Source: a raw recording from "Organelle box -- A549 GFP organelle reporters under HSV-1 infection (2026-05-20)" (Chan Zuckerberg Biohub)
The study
Live A549 human lung adenocarcinoma cells, each well carrying one GFP-tagged organelle marker, are filmed uninfected or infected with mCherry-tagged herpes simplex virus 1 (HSV-1) at MOI 3. The collection allows organelles to be compared with and without infection.

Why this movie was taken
It is one field of the uninfected control, well A3, for the LAMP1 marker (9 control fields; 15 infected fields in well B3). Fields of one well may overlap and are not independent replicates. Four panels of the same field: top left, GFP-LAMP1 (lysosomes), maximum projection that may not span the cells' whole depth; top right, label-free phase, one plane, reconstructed from brightfield; bottom left, the virus's mCherry channel, one plane (no virus was added here); bottom right, Hoechst (DNA), one plane. Spinning-disk confocal, 0.349 µm per pixel. Eight frames, every 3 h from 0 to 21 h, timed from virus addition to the infected wells. Cells can move, divide or detach unseen between frames. Fluorescence is reduced in size, with fixed contrast and gamma 0.7; the brightest parts can saturate. Bleaching, drift and focus are uncorrected.

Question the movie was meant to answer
Without virus, how do the LAMP1 signal, the cells and their nuclei look over 21 h, and do they change, as a baseline for the infected wells?

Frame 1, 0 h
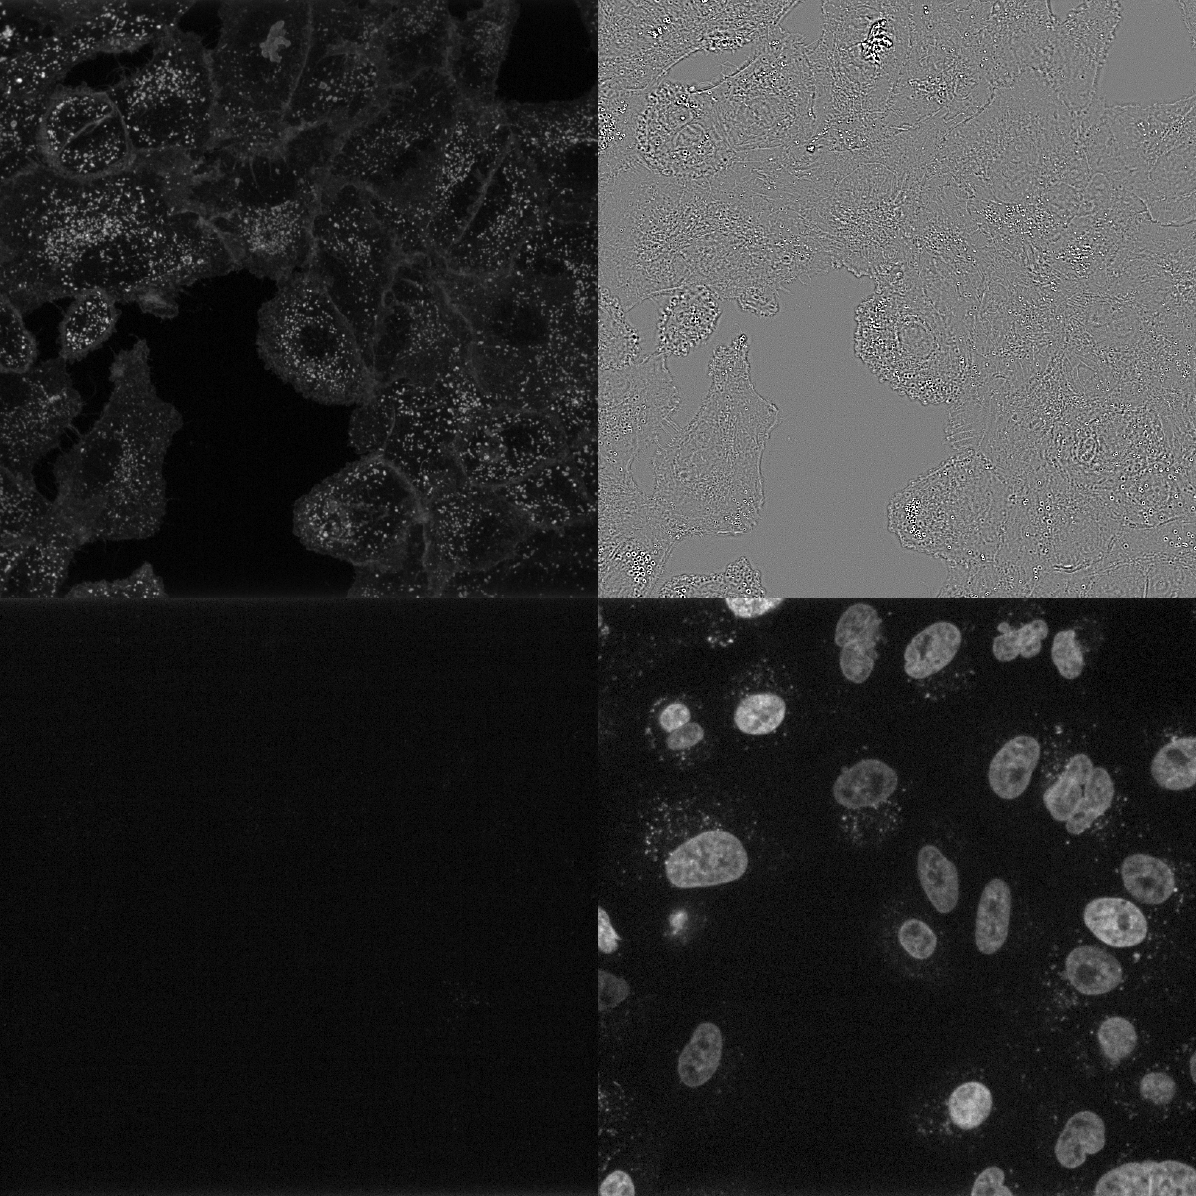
These A549 cells are carrying out routine endocytic and degradative traffic. LAMP1 is a heavily glycosylated membrane protein of late endosomes and lysosomes, the acidic compartments that digest endocytosed and autophagic cargo. In cells generally, motors carry these organelles along microtubules, inward to the nucleus or outward to the edge. Without virus, this field tests how much lysosomes, cells and nuclei change by themselves, so that HSV-1 effects can be told apart.

At 0 h the cells form a spread, incomplete sheet around open substrate. GFP-LAMP1 marks many separate puncta, dense beside some nuclei and sparser toward the margins. Fainter signal outlines cell borders, so some LAMP1 is probably at the plasma membrane, perhaps helped by overexpression. Hoechst-positive specks lie in the same juxtanuclear region as the lysosomes in the large cell bordering the gap; dye trapped in acidic lysosomes is likely, though mitochondrial DNA is possible.

Most nuclei are smooth ovals with dark nucleoli, in interphase; a few are lobed or oversized, suggesting earlier division errors. One rounded unit holds two small nuclei separated by a LAMP1-positive line, probably newly divided daughters. A small rounded cell with compact DNA may be dying or mitotic. The mCherry channel is essentially dark, as expected without virus.

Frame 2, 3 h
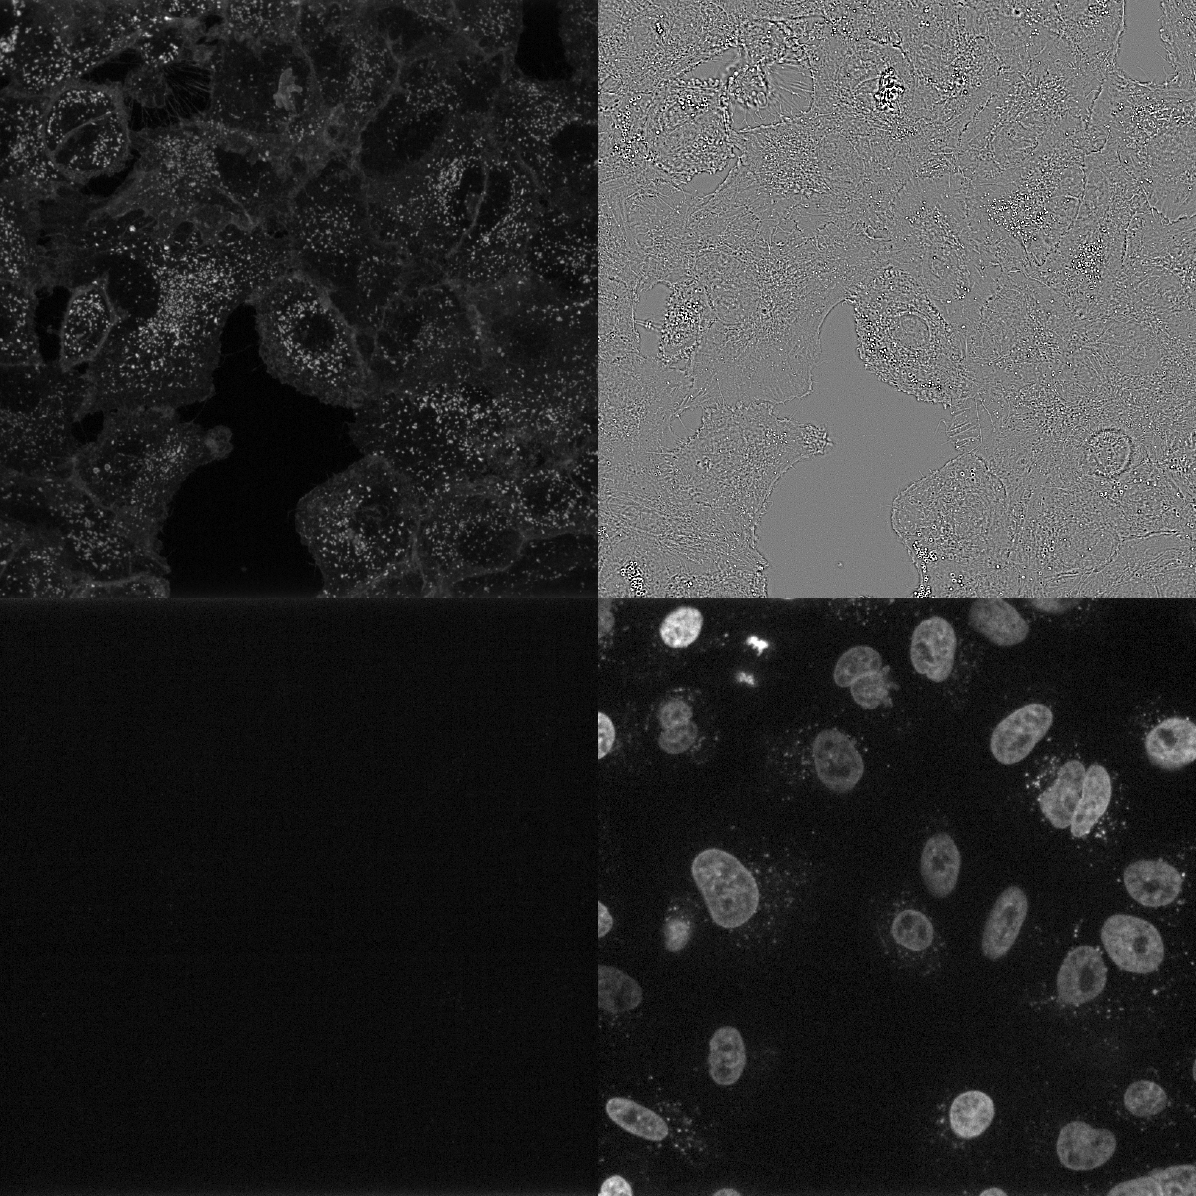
At 3 h the uninfected cells are dividing and closing the gap. Near the upper border, a cell has separated its chromosomes into two small, very compact Hoechst masses, so it is in late anaphase or telophase. LAMP1-positive threads beside it are probably retraction fibres left by mitotic rounding. The cell probably came from a bright interphase nucleus nearby at 0 h.

The oversized-nucleus cell has advanced into the gap; its lysosomes now cluster on the gap-facing side of the nucleus, perhaps after the microtubule organiser repositioned. Hoechst specks moved with them, strengthening the trapped-dye reading.

The paired small nuclei remain enclosed together, so "newly divided daughters" is less certain; a binucleate or cell-in-cell structure is possible. The small compact cell persists undivided, making mitosis unlikely. On the other side of the sheet, phase shows a newly rounded outline where an in-plane nucleus has vanished, possibly a cell rounding above the Hoechst plane. mCherry stays dark.

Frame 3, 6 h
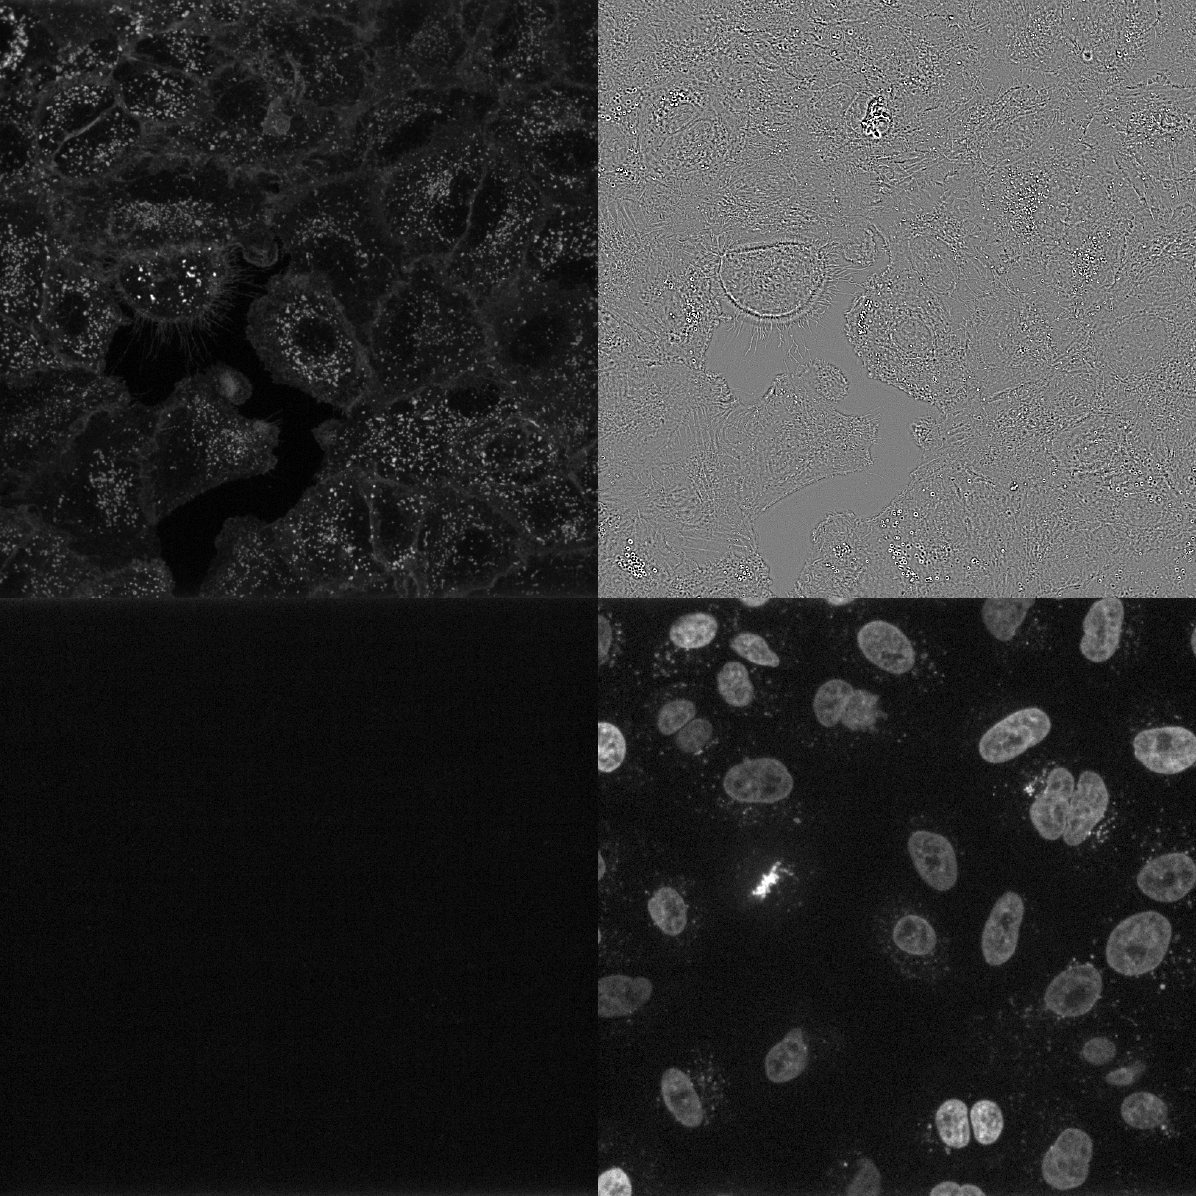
At 6 h the uninfected sheet is proliferating. The oversized-nucleus cell has entered mitosis: its chromosomes form a dense, irregular plate with arms protruding (late prometaphase or metaphase), and its rounded body stays tethered by LAMP1-positive retraction fibres. Its lysosomes look bright and clumped, probably partly because rounding stacks them in the projection. The 3 h anaphase/telophase cell has produced two small, decondensed nuclei. Beside the lower gap, a bright nucleus has been replaced by a close pair, probably daughters of an unseen division. Two small nuclei where the cell had rounded on the other side support mitosis there.

The gap reopens beneath the rounded cell but narrows below, where neighbours advance. The small compact cell has spread and its nucleus looks ordinary, so my "dying" reading now looks wrong. The paired nuclei have separated across the LAMP1 line, again favouring two abutting cells. mCherry stays dark; these changes are virus-free baseline.

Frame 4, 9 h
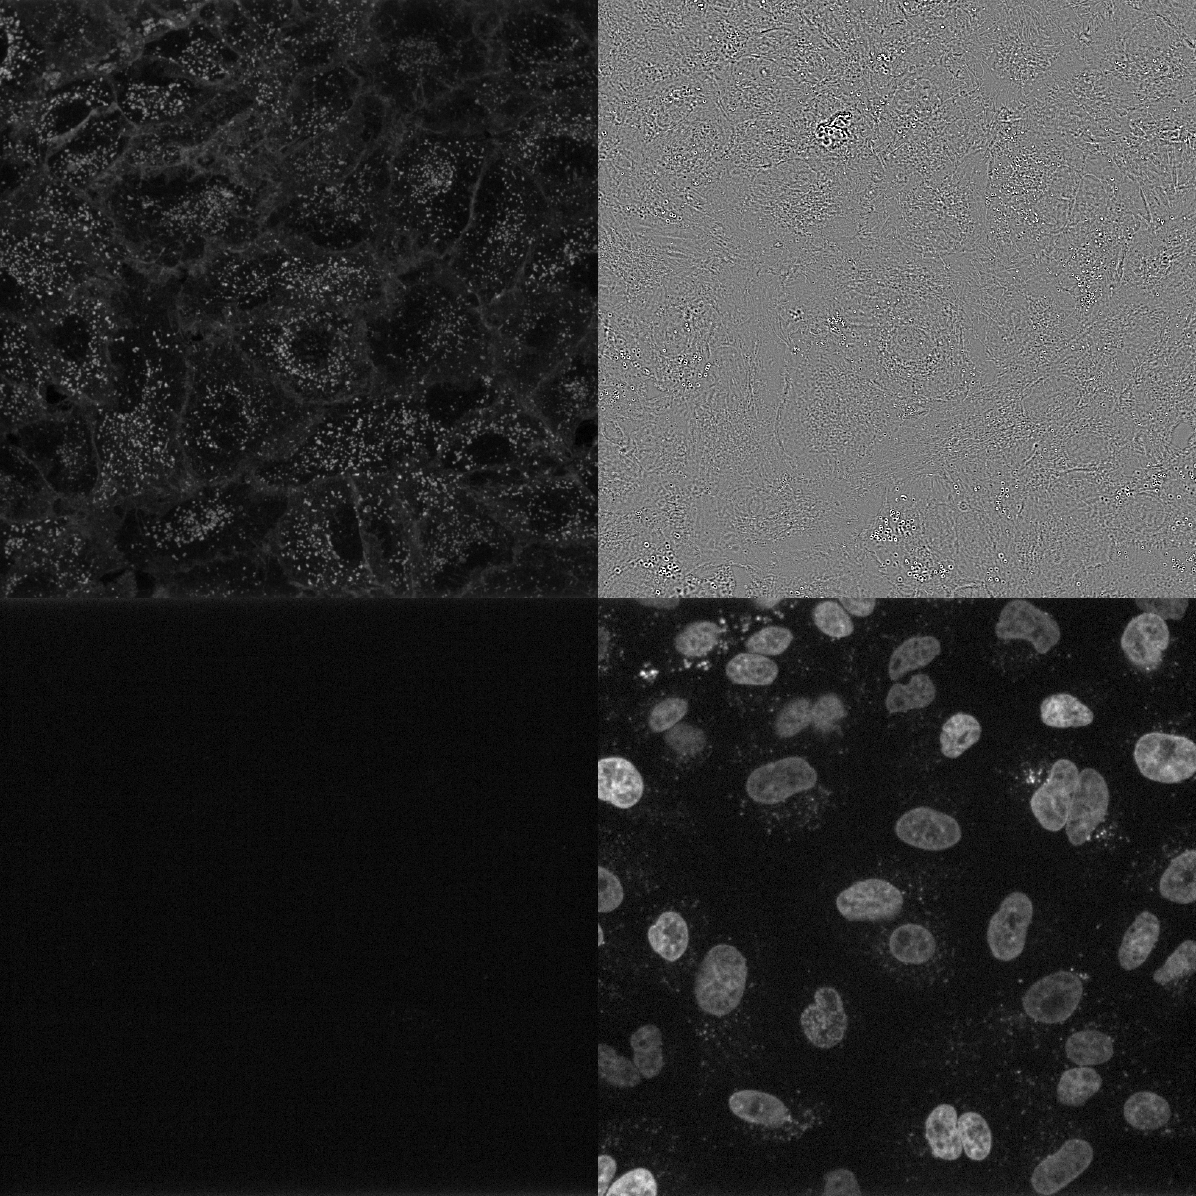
At 9 h the uninfected sheet has closed the main gap by a mix of division and spreading; bare substrate falls from about 6% of the field at 6 h to under 1%. The cell at the metaphase-like plate has gone: two large nuclei with decondensed chromatin now lie in and beside the former gap, probably its daughters re-spread over open substrate. Neighbours advanced too. No retraction fibres or bright lysosomal clumps remain there; separate puncta lie around the new nuclei. The clumping was therefore reversible and probably tied to mitosis, not lasting lysosomal damage, though this does not show that rounding itself caused it.

Elsewhere, four single interphase nuclei have been replaced by pairs of smaller ones: a bright pair already well separated, one in the upper sheet, one at the far side and one at the field edge beside the former gap. Divisions between frames are the likely explanation. The two small nuclei from 6 h have widened only slightly, so post-mitotic re-expansion is slow or hidden by the single plane. One nucleus near the former gap is now notched and granular, perhaps squeezed by crowding. LAMP1 stays punctate and mCherry dark, so this crowding is baseline behaviour.

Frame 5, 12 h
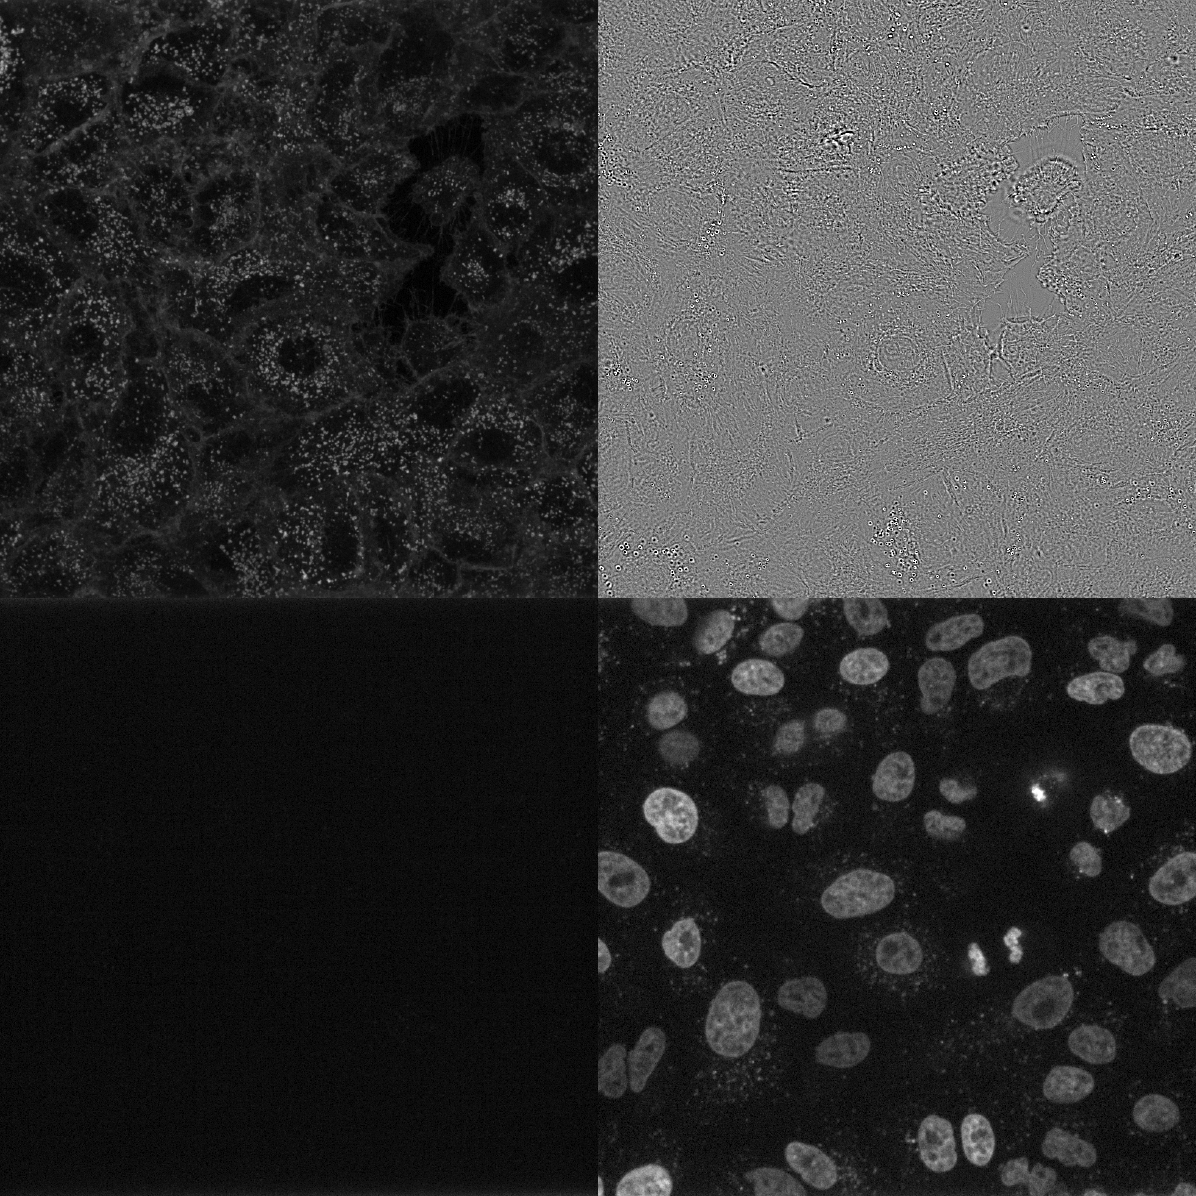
At 12 h the uninfected sheet is still dividing, and mitotic rounding is probably pulling open fresh gaps. Where a single oval nucleus lay at 9 h, two compact chromosome masses now face each other, so that cell is in late anaphase or telophase. Its lysosomes are few and dim, but the interphase cell there was already poor in bright LAMP1 puncta, so mitosis need not explain that.

Just above, the overlapping, speck-flanked pair of nuclei is gone. A rounded cell there holds one very bright, compact DNA mass with a fainter smear. LAMP1-positive retraction fibres radiate from it across bare substrate, as they do from the dividing cell below, so mitosis partly outside the Hoechst plane is likelier than pyknosis in a dying cell. Two smaller nuclei with Hoechst specks beside it may be daughters of the other member of the pair.

Three other single nuclei have been replaced by smaller pairs, probably through unseen divisions. One was the notched, granular nucleus, so early chromatin condensation now seems likelier than crowding. Elsewhere lysosomes remain punctate, including a stable perinuclear ring, and mCherry stays dark: rounding and gaps can occur without virus.

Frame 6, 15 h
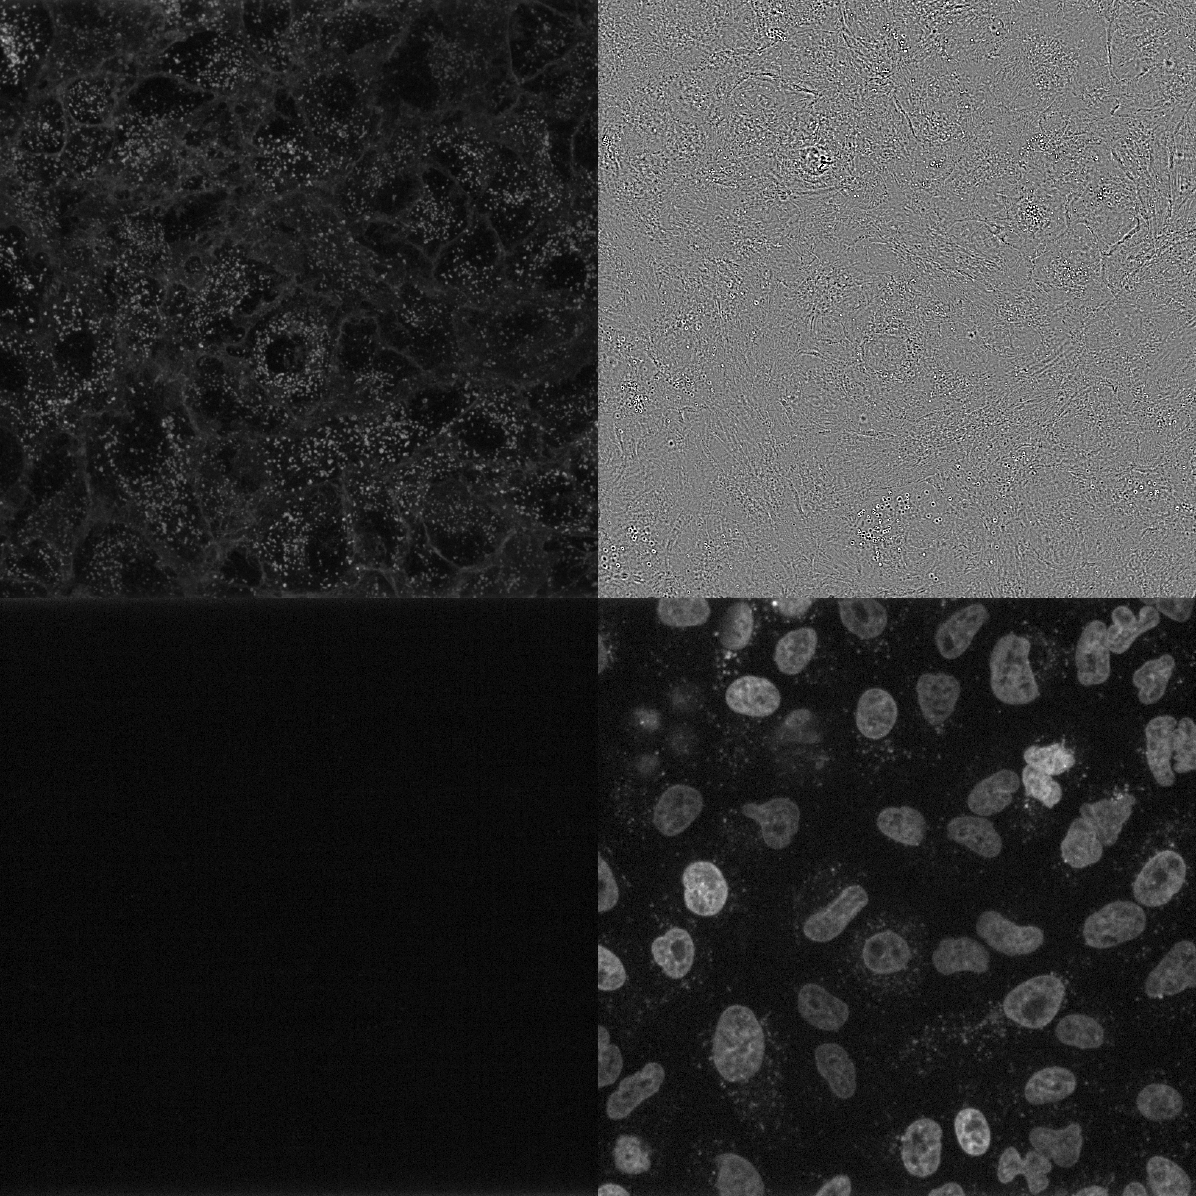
By 15 h the uninfected cells have completed their divisions and re-spread, sealing the gaps that opened around the rounded cells at 12 h. The anaphase/telophase cell has left two broad, decondensed nuclei where its compact chromosome masses lay, and its retraction fibres and the bare substrate are gone. Beside it, the very bright DNA mass has given way to two bright, lobed nuclei in contact, supporting mitosis partly out of plane. A thin LAMP1 border runs between them, so these are probably two daughter cells pressed together. The lobed outlines could reflect incomplete nuclear re-expansion or a segregation error. Nearby pairs of small nuclei have enlarged too, as expected in early G1.

The two abutting small cells enclosed together since 0 h have probably both divided. Where their two nuclei and single LAMP1 partition lay, four faint, blurred DNA masses now lie in about four small rounded compartments outlined by LAMP1 and filled with separate puncta. Near-simultaneous division would suit sister cells, and the blur suggests the small daughters sit outside the Hoechst plane; fragmentation in dying cells is not excluded.

Lysosomes stay punctate, the perinuclear ring persists, and mCherry stays dark.

